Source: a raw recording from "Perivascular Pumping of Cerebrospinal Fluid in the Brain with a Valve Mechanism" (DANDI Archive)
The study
The authors image penetrating branches of the middle cerebral artery by two-photon microscopy in living mice, at two depths (0 and 100 µm), with air puffs to the whiskers. They ask how arterial wall motion could pump cerebrospinal fluid along the spaces around these vessels.

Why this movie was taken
It is one of many similar recordings from several mice, not chosen for what it shows, so it may be uneventful. A female C57BL/6JRj mouse, 87 days old, is imaged at the upper plane (0 µm). FITC dye in the blood makes vessel lumens bright, so lumen width reports vessel diameter; the vessel wall and the surrounding fluid are not labelled. There is one grayscale panel. The round profile near the centre is the penetrating artery in cross-section; other vessels lie around it. Baseline 0 to 30 s, air puffs 30 to 60 s (protocol timing), no stimulus 60 to 89 s. There are 178 frames, each averaging 57 raw frames (0.5 s), so heartbeat pulsation is not resolved. Contrast is fixed, gamma 0.8; enlarged 3x; motion and bleaching are not corrected. Comb-like edges are a scan artefact. Scale not recorded; the picture may be rotated or mirrored.

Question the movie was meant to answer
Does the diameter of the penetrating artery change during or after whisker stimulation, and if so when and how?

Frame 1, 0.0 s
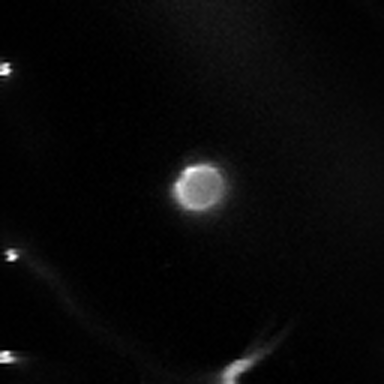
The penetrating artery carries blood from the pial branches of the middle cerebral artery down into the cortex, and here it is cut almost straight across, giving a nearly round lumen. Endothelium lines it, and smooth muscle wrapped around it sets the diameter by balancing contractile tone against blood pressure. Neither the wall nor the fluid-filled perivascular space outside is labelled, so both are lost in the dark surround. FITC stays in the plasma: the tissue beside the artery is dark, consistent with an intact vessel barrier, and the one broad, faint band of signal farther off is more probably a larger vessel out of focus than leaked dye. The lumen's brighter rim and duller core probably reflect a cell-poor plasma layer at the wall around a stream of red cells, which exclude the dye; dye held at the endothelial surface could add to it. Small vessels at the edges and a branched one below fill with the same plasma label.

In other work, whisker-driven cortical activity relaxes arterial smooth muscle within seconds, raising local flow. Widening of the lumen would push the wall outward and could displace perivascular fluid, which is the link this study is testing.

No puff has been given yet, so this frame sets the resting diameter. One frame cannot show whether that tone is steady or already drifting through spontaneous vasomotion.

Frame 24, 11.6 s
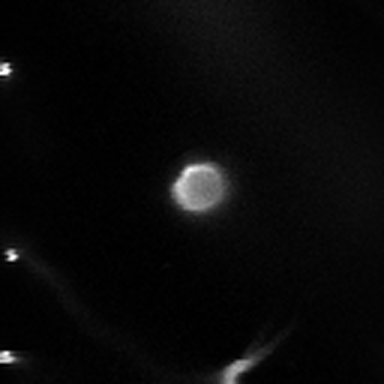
The penetrating artery holds a nearly steady resting tone through this first part of the baseline. Its lumen stays round and in place, and any widening since the start is at most a few percent, too close to the blur of its edge to call a dilation. Smooth muscle contraction and blood pressure are therefore probably close to balance. Slow vasomotion, which in other work cycles over roughly ten seconds, is either weak here or too small to separate from noise; heartbeat pulsation is averaged out.

The plasma-bright rim persists but is consistently stronger along one side. A cell-poor plasma layer alone should be roughly even around the wall, so the artery probably also tilts or curves slightly through the focal plane, or its red-cell stream runs off-centre.

The neighbouring vessels keep their positions and filling, so the tissue has not shifted noticeably, and the tissue around the artery remains free of obvious dye leakage.

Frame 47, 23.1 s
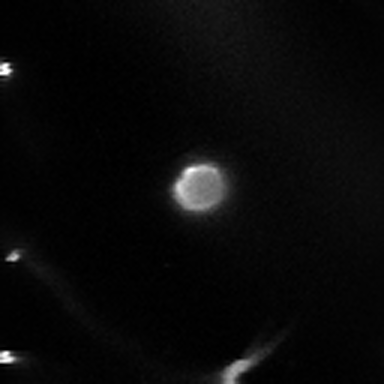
The penetrating artery keeps its resting tone through most of the baseline. Its lumen stays round, in place and the same width within edge blur, so its smooth muscle shows no clear vasomotion cycle over the first 23 s. That gives a steady reference for judging any response once puffs begin at 30 s.

The one clear change is in a small vessel at the margin, where the faint curved branch ends. Its plasma signal drops between 17.1 and 19.1 s and stays lower, while its bright two-lobed profile becomes smaller and slanted. Neighbouring vessels and the artery hold their brightness, which argues against bleaching or a shift of the whole focal plane.

Because each frame averages half a second, single passing red cells should blur out. A lasting step more probably means that more red cells entered the vessel, or that a blood cell lodged there, displacing labelled plasma. A slight local movement out of focus is also possible; flow cannot be read directly here.

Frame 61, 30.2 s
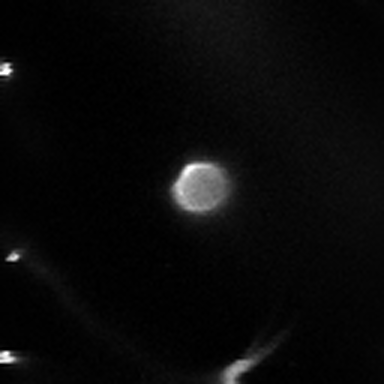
The penetrating artery holds its resting tone almost to the end of the baseline and then starts to dilate abruptly, so its smooth muscle is probably relaxing. Its lumen stays within about 1% of its resting width to 29.2 s, then is roughly 2 to 3% wider at 29.7 s and 4 to 5% wider at 30.2 s. The edge moves outward on all sides, most on the side away from the brighter plasma rim and least at the shoulder beside that rim. Resting frames scatter by less than 1%, so a step of this size is real.

The rise begins within about half a second of the scheduled first puff at 30 s. That is close enough to suspect the stimulus, but in other work arterial dilation lags whisker drive by about half a second or more, and puff times here come from the protocol rather than a recording. A timing offset, whisking or arousal as the trial starts, or a spontaneous relaxation could each explain it. A small focal shift along a tilted artery could add to it, although the neighbouring vessels barely change.

The resting reference before this step is flat. The small marginal vessel stays dim but refills slowly, from about 60% of its starting plasma signal just after the loss to about 75%.

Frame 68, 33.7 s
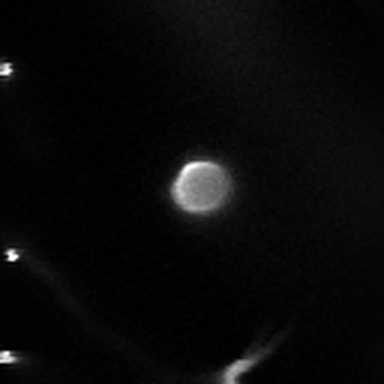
The penetrating artery dilates in two steps over the first four seconds of the puff period, so its smooth muscle is probably relaxing. The first step levels off about 5% above resting width by 31 s and slips back to about 4% near 32 s. A second, larger rise starts at about 32.7 s and carries the lumen to about 8% by 33.7 s. The wall moves most on the side away from the plasma-rich rim, while the shoulder barely moves.

A rise within the first few seconds is what whisker drive should produce: in other work, air puffs to the whiskers dilate penetrating arterioles to an early peak within 5 s (PMC9780254). The second step therefore fits an evoked response well. The first, which began almost with the scheduled onset, could be its start, an arousal response or a spontaneous relaxation that happened to come just before it.

The small marginal vessel also changes: it refills with labelled plasma from about 32.2 s and is compact and two-lobed again by 33.2 s. Its plasma loss was therefore reversible, ending after roughly 14 to 15 s. That fits a transient blood-cell plug or red-cell-rich episode, though a long one, as most capillary stalls last under 8 s (PMC10495839). Higher flow may have helped clear it, but one event near puff onset could be coincidence, and a local focus shift remains possible.

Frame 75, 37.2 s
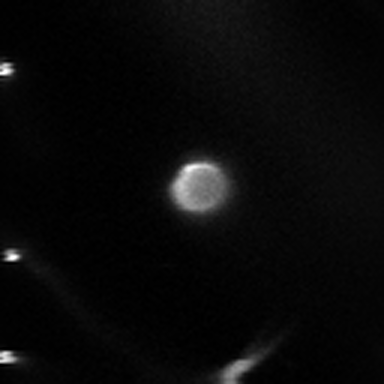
The penetrating artery reaches the peak of its first dilation and then begins to regain tone while puffs are still due. Its lumen is widest at about 34.2 s, roughly 9 to 10% above resting width, holds near 9% to 35 s and falls to about 5% by 36.7 to 37.2 s. Most of the inward movement is on the side away from the plasma-rich rim, where most of the widening also appeared; the shoulder hardly moves.

The peak comes about 4 s after the scheduled first puff, which suits an evoked dilation. The early retreat is less expected: in awake mice given 30 s of whisker puffs, average arteriole diameter keeps rising while stimulation lasts (PMC9780254). Here the drive may adapt or puffs may come unevenly; a vasomotion swing timed by chance is also possible. The branched vessel loses sharpness while the artery is wide, so some movement of tissue or focus accompanies the dilation and may affect its apparent size.

At 37.2 s the rim softens and the neighbouring vessels smear together, so the animal may have moved briefly, but that width lies close to the course of the narrowing. The small marginal vessel keeps its plasma signal, so its refilling has lasted about 4 s so far.

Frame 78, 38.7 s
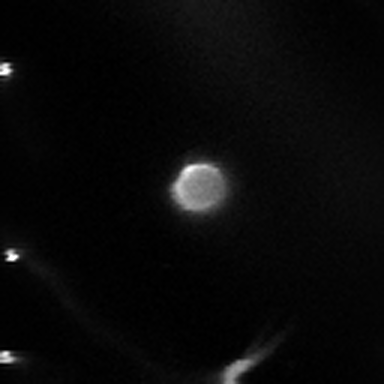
The penetrating artery keeps narrowing nearly 9 s into the puff period, so its smooth muscle is still regaining tone and shows no sustained evoked relaxation. The lumen falls from about 5% above resting width at 37.2 s to 1 to 2% above it at 38.7 s. The loss is largest in the first half second, as the tissue stops moving and the rim sharpens, but it continues in each later frame. Smearing can therefore have added only a little to the 37.2 s width; most of the change is a continuation of the narrowing already under way.

The artery has now given back most of its first dilation about 4 to 5 s after the peak, with puffs still due. An evoked dilation that fades or adapts would look like this, and so would one swing of slow vasomotion.

The two arms of the branched vessel separate again, and the small marginal vessel keeps its plasma signal, so the disturbance was brief and its refilling has held for over 5 s.

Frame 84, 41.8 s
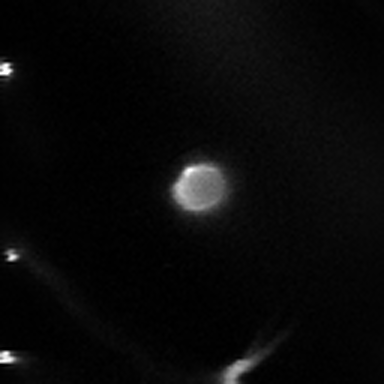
The penetrating artery returns to its resting tone about 12 s into the puff period: its lumen loses a last 1 to 2% and settles at its baseline width by about 41 s. The first dilation has therefore reversed completely while puffs are still due, and no renewed relaxation shows by 41.8 s. Whatever relaxed the smooth muscle near puff onset did not last, whether because the drive adapted or because this was one swing of vasomotion.

What changes slightly is the plasma pattern inside. The core dims a little while the rim stays bright on its stronger side, where the outline also looks flatter, with a small shoulder. A denser or more off-centre red-cell stream could displace dye from the core, but a small focus change along a tilted artery is as likely, so I would not read the flattening as local constriction.

The small marginal vessel looks dimmer in the last frame after holding its plasma signal until then; a single frame cannot show whether red cells are displacing plasma again.

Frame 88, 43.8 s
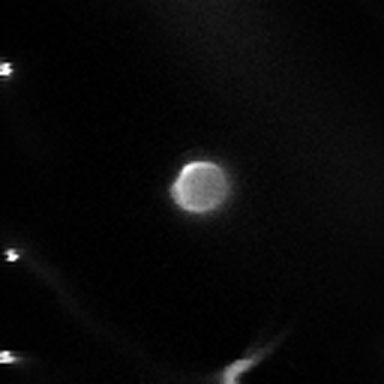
The penetrating artery begins to dilate a second time nearly 14 s into the puff period, so its smooth muscle is probably relaxing again. Its lumen is still at resting width at 42.8 s, gains about 2% by 43.3 s, then more clearly in the next half second, ending roughly 7% wider than at 41.8 s. The edge moves outward on most sides, while the small shoulder beside the brighter rim stays nearly in place, perhaps where the artery bends or a branch leaves.

Neighbouring vessels hold position, which argues against sideways movement, though a focal shift along a tilted artery is still possible. The response near puff onset had already faded fully, so this could be a fresh response if the puffs come in bursts, a late response to continued stimulation, a response to the animal moving, or another vasomotion swing. One frame carries most of the gain, so it needs to persist.

The small marginal vessel regains its plasma signal by 42.3 s; its dimming at 41.8 s was only a flicker.

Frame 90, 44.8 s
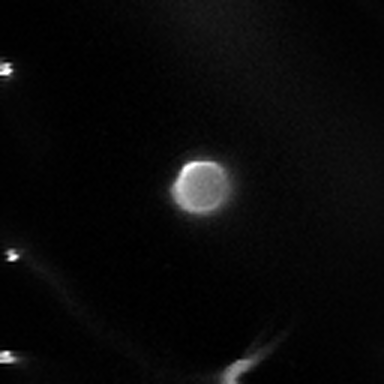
The penetrating artery keeps widening to 44.8 s, so the rise at 43.8 s was not a one-frame fluctuation and the smooth muscle is probably still relaxing. The lumen gains roughly another 3 to 4%, most of it in the first half second, and stands about 10% above its resting width. The quick step is therefore giving way to a plateau, at about the same size as the first dilation. Most of the gain is on the side opposite the flattened, plasma-bright part of the rim.

The plasma-bright rim now also shows more clearly along the side where it was weak, around a duller core. The red-cell stream may have become more centred, leaving a more even cell-poor layer, but a small change in focus along a tilted artery could do the same. The neighbouring vessels hold position, which makes a large shift unlikely, although the branched vessel is slightly less sharp, so a small shift of tissue or focus probably accompanies the dilation.

Nearly 15 s into the puff period, this timing still fits a second or late puff response or a spontaneous vasomotion swing; how long it lasts may help separate them. The small marginal vessel keeps its plasma signal.

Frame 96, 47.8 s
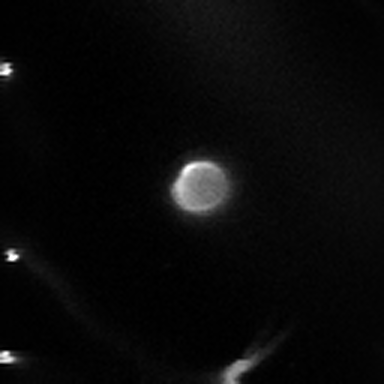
The penetrating artery stays dilated for about another two seconds, then probably begins to narrow while puffs are still due, so its smooth muscle may be regaining tone. Its lumen holds its width to about 46.3 s, then loses roughly 2 to 4% by 47.8 s, mainly on the side away from the brighter plasma rim. That loss is within edge blur and leaves the lumen still wider than at 41.8 s. The rise that began near 43 s was therefore faster than this decline.

A partial retreat during continuing stimulation fits a vasomotion swing, but an evoked response that adapts would look similar. The shoulder beside the bright rim stays in place, so it is more likely a bend or branch origin than local constriction.

The rim on the weaker side fades again, so the apparent centring of the red-cell stream at 44.8 s did not last; a small focal shift could contribute to both changes. Neighbouring vessels hold position, and the small marginal vessel keeps its plasma signal.

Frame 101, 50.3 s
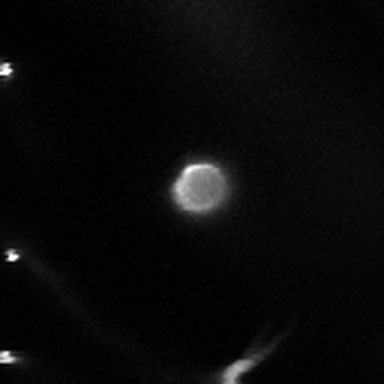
The penetrating artery keeps narrowing slowly about 20 s into the puff period, so its smooth muscle is probably still regaining tone. Its lumen loses roughly another 3 to 4% by 50.3 s, in small steps rather than one jump, and now stands about 3% above its resting width. It continues the decline suspected at 47.8 s and makes a chance fluctuation unlikely.

The edge now moves inward mostly along part of the brighter plasma rim, while the opposite side moves less and the shoulder barely shifts. Uneven inward movement could mean the wall is held more firmly on some sides, or that a tilted artery has moved slightly in focus; the nearly unchanged positions of neighbouring vessels argue against a large sideways shift.

Added to the earlier loss, this reverses most of the widening that began near 43 s. Puffs should still be running, so the second dilation, like the first, rises quickly and fades during stimulation. Two transient swings fit vasomotion or a response that is repeatedly renewed and adapts; they do not fit one sustained evoked dilation. The small marginal vessel keeps its plasma signal.

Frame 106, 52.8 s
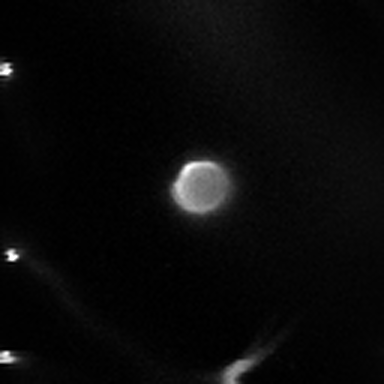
The penetrating artery stops narrowing and widens again about 23 s into the puff period, so its smooth muscle has probably relaxed for a third time since puffs were due. Its lumen stays about 3% above resting width to 51.8 s and gains about 2% by 52.3 s. Most of the change comes in the last half second, leaving it roughly 5 to 6% wider than at 50.3 s. The edge moves outward on most sides except at the shoulder, as in the rise near 43 s, which supports that spot being a bend, a branch origin or a more firmly held part of the wall.

The fast rises now fall near 33, 43.5 and 52.5 s, about 9 to 10 s apart, with slower falls between them. That argues against a single adapting response. It fits slow vasomotion, which in mice runs at about 0.1 Hz (PMC11023696), but also a response renewed by successive groups of puffs, whose timing is not recorded. The last step rests largely on one frame and must persist. Neighbouring vessels stay put, but a focal shift along a tilted artery could contribute.

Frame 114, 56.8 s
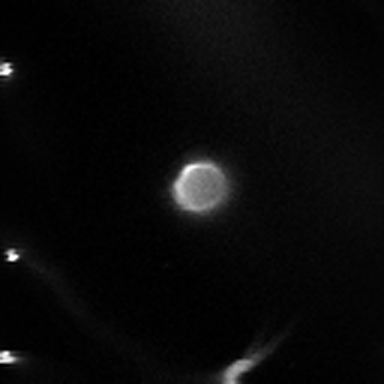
The penetrating artery widens slightly more, holds for about a second and then narrows while puffs are still due, so its smooth muscle is probably regaining tone again. Its lumen peaks about 11% above resting width near 53.8 s, which shows the rise at 52.8 s was not a one-frame fluctuation. It is still about 10% wide at 54.3 s, then falls to roughly 6% by 56.3 s and 5% by 56.8 s, undoing more than half of the dilation. Most of the inward movement is on the side away from the brighter plasma rim, while the shoulder barely moves.

This is the third rise, short plateau and fall of the puff period, with the last two plateaus about 8 to 9 s apart. Reversal during continuing stimulation weighs further against one sustained evoked dilation. The even spacing suits slow vasomotion, but repeated responses to groups of puffs would look the same. Neighbouring vessels hold position, but the branched one is least sharp at this peak, so a small focal or tissue shift could contribute. The small marginal vessel keeps its plasma signal.

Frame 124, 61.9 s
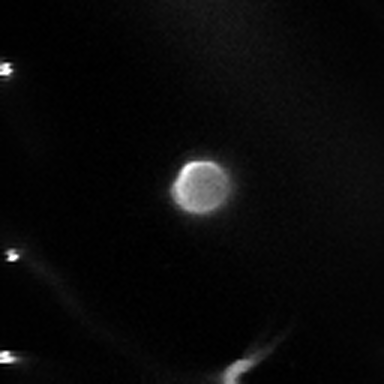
The penetrating artery widens for a fourth time around the scheduled end of the puffs, so its smooth muscle has probably relaxed again. Its lumen first narrows by about 3% to a low near 59.4 to 59.9 s, still about 2% above resting width. It begins to recover at 60.9 s and widens quickly to about 10% above rest at 61.9 s, ending about 5% wider than at 56.8 s. The edge moves outward on most sides but little beside the shoulder, leaving a shallow indentation, as if that part of the wall is held or bends there.

The four fast rises, near 33, 43.5, 52.5 and 61.5 s, are 9 to 10 s apart. Such spacing suits slow vasomotion, but it does not show that the rhythm is spontaneous: the artery was quiet for the whole baseline, and the swings appeared only once puffs were due. The latest rise comes 1 to 2 s after the puffs should have stopped, so it could be a response to the last puffs or to their ending; in other work, mice run at both the onset and the offset of whisker stimulation (PMC9780254). A further rise near 70 s would favour a self-sustained rhythm. Neighbouring vessels hold position, and the small marginal vessel keeps its plasma signal.

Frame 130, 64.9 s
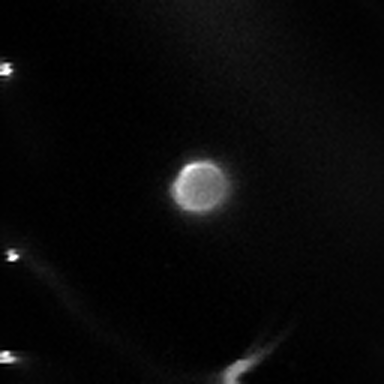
The penetrating artery holds its fourth dilation for about 1.5 s and then begins to narrow, so its smooth muscle is probably regaining tone. Its lumen peaks about 10% above resting width near 62.4 s and is still about 9% wide at 63.4 s, which shows that the rise at 61.9 s was not a one-frame fluctuation. It then loses roughly 3% by 64.9 s, repeating the quick rise, short plateau and slower fall of the three earlier swings.

Most of the inward movement is on the sides away from the brighter plasma rim. The shoulder barely moves, so its indentation grows shallower and the outline rounder, as expected if the rest of the wall moves around a held or bent spot; a small focal shift along a tilted artery could contribute.

Puffs should have ended about 5 s ago. The same pattern just after them could mean slow vasomotion carrying on without stimulation, but a brief response to the last puffs or to their end would also be fading now. Neighbouring vessels hold position, and the small marginal vessel keeps its plasma signal.

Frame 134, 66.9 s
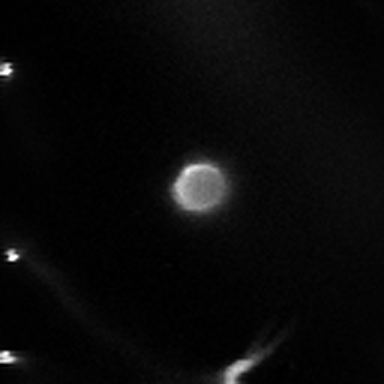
The penetrating artery keeps narrowing about 7 s after the scheduled end of the puffs, so its smooth muscle is probably still regaining tone. Its lumen loses roughly another 4% by 66.9 s, in small steps with no single jump, and is now about 2% above its resting width. The fourth dilation has therefore been cancelled, down to the level it started from.

The inward movement is on the side away from the brighter plasma rim and also along part of that rim, while the edge at the shoulder moves least. That again suggests a held or bent spot in the wall. The arms of the branched vessel separate a little more clearly, so a slight focal change could contribute, although neighbouring vessels keep their positions.

The slow fall resembles the earlier ones, but it suits either slow vasomotion or a fading response to the last puffs; a rise near 70 s remains the better test. The small marginal vessel keeps its plasma signal.

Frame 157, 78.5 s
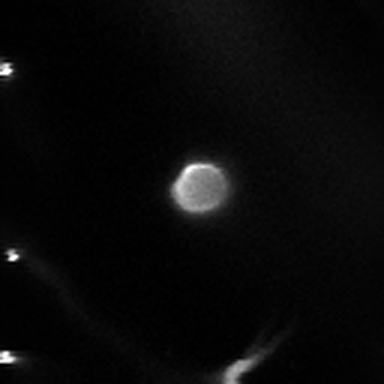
The penetrating artery holds a nearly steady tone after its fourth narrowing, and no full dilation follows near 70 s. Its lumen makes only a ripple of about 1% between 68 and 71 s and otherwise settles slowly, from about 2% above resting width at 66.9 s to about 1% near 75 s, whereas the earlier swings reached roughly 10%. It then gains about 3% between 76.5 and 78.5 s, while the outline beside the shoulder flattens again. That resembles the start of earlier dilations but is smaller and slower, so any smooth-muscle relaxation is weak.

A self-sustained 9 s rhythm should have produced another large swing here. Its absence, with the quiet baseline before the puffs, ties the four large dilations to the puff period and its end. Whisker drive, or the arousal and movement that puffs cause, is therefore a likelier trigger than vasomotion running by itself, although stimulation could also have strengthened vasomotion for a while. Neighbouring vessels hold position, and the small marginal vessel keeps its plasma signal, so its refilling persists.

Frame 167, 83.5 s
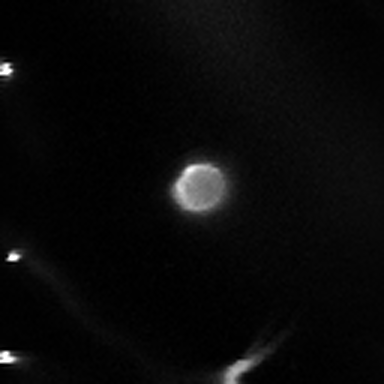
The penetrating artery peaks weakly and then gives the gain back, so its smooth muscle probably relaxed only slightly and briefly before regaining tone. Its lumen reaches about 5% above resting width at 79.0 s, then narrows slowly to about 1% by 83.5 s. The edge moves inward by about the same amount on all sides, unlike the lopsided swings of the puff period. This small rise and slow fall, about 20 s after puffs should have ended, is the clearest candidate for spontaneous vasomotion, though a slight focal shift could contribute.

The small marginal vessel changes shape between 81.0 and 82.0 s: one lobe of its profile loses about a third of its plasma signal, leaving it smaller and slanted, as it looked near 18 s. This time the other lobe stays as bright or slightly brighter, and the total falls by less than a tenth, against about 40% before. So there is no general plasma loss. Red cells or a lodged blood cell may occupy part of the vessel, but a small tilt or focus change would redistribute signal in the same way; neighbouring vessels hold steady.

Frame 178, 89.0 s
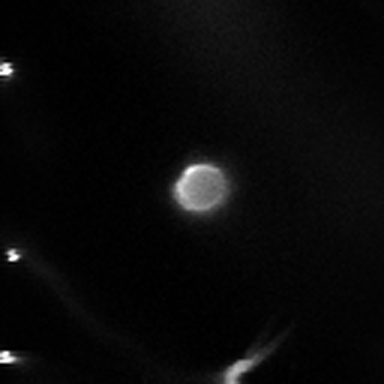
The penetrating artery ends the recording at a nearly steady tone: its lumen varies by only about 1% from 83.5 to 89.0 s, about 1% above its resting width, and the shoulder keeps its shape. Its smooth muscle therefore shows no clear rebound nearly 30 s after puffs should have ended.

The small marginal vessel regains its compact, two-lobed plasma profile by about 85 s and keeps it, so this partial change lasted only 3 to 4 s. A brief blood-cell plug in part of the vessel fits, but the branched vessel's arms also look sharper by the end, so a small focus change is at least as likely.

Over the whole movie, the artery showed no single sustained dilation. It was steady before the puffs, then dilated four times by roughly 10%, with peaks near 34, 45, 54 and 62 s, and fell back after each. After the puffs it settled, apart from one weak rise near 79 s. A whisker-driven or arousal-driven response that came in repeated waves explains this best; one trial cannot exclude spontaneous vasomotion as part of it.

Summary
The penetrating artery carries blood into the cortex, and its smooth muscle sets lumen width by balancing tone against pressure. From 0 to 29 s that width stayed within about 1% of its mean, after a slight settling in the first 2.5 s. It then dilated four times, peaking near 34, 45, 54 and 62 s, each time by about 9 to 11%. The first rise had two steps, about 5% starting at 29.7 s and a larger one from about 32.7 s. Each rise took 2 to 3 s and each fall about 5 s.

The lumen returned fully to rest at about 42 s, but only to 2 to 3% above rest before the third and fourth dilations. After about 67 s it stayed within 3% of rest, except for one weak rise to about 5% near 79 s, and ended about 1% above rest. Smooth-muscle relaxation is the likely cause. The branched vessel loses sharpness at each peak, so a small shift of tissue or focus accompanies the dilations and may alter their apparent size.

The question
Yes, the diameter changes, and the change belongs to the puff period and its end: flat baseline, four large dilations, then near-quiet. It is a train of transient dilations, not one sustained one, and the lumen returned to rest in mid-stimulation. A second recording of the same mouse, 100 µm deep, is also quiet before the puffs, then peaks near 35, 44, 52 and 63 s and settles afterwards. That repeat makes a chance run of vasomotion unlikely. Recordings from three other mice share some of these times, weakly or in part, and in a fourth I found no clear response, so the pattern is not universal.

What remains open is the trigger. Whisker-driven cortical activity, puffs grouped in time, and arousal or running could each produce it. In other work, 30 s of whisker puffs gives an average dilation that grows while stimulation lasts, and mice run at its onset and offset (PMC9780254). The first small step began at the scheduled onset, too early to be securely evoked, and puff times are not recorded.

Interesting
First, the artery wall moves unevenly: during the large dilations the sides away from the shoulder move out about four times as far as the edge at the shoulder. A branch origin, bend or tethered wall could make fluid displacement asymmetric. I am confident of the pattern, not its cause. Image stacks with labelled wall and perivascular fluid would test it.

Second, the dilations recur every 9 to 10 s, close to the roughly 0.1 Hz of spontaneous vasomotion in mice (PMC11023696), yet start and stop with the puffs. Stimulation may recruit vasomotion, or the puffs may come in groups. The last large rise comes 1 to 2 s after the puffs should end, so it may be an offset response. I have moderate confidence. Recorded puff times, with whisking, running and pupil, would separate these.

Third, the small marginal vessel loses about 40% of its plasma signal within half a second at 18 s, refills slowly, and recovers fully at 32 to 33 s. A blood-cell plug or red-cell-rich episode is possible, though most capillary stalls last under 8 s (PMC10495839). From about 81.5 to 85 s only one lobe of its profile dims and the total barely changes, so that event may be focus or tilt. Confidence is low, as the two-lobed profile may include the comb-like scan artefact. Fast line scans of red cells with focus tracking would distinguish these.

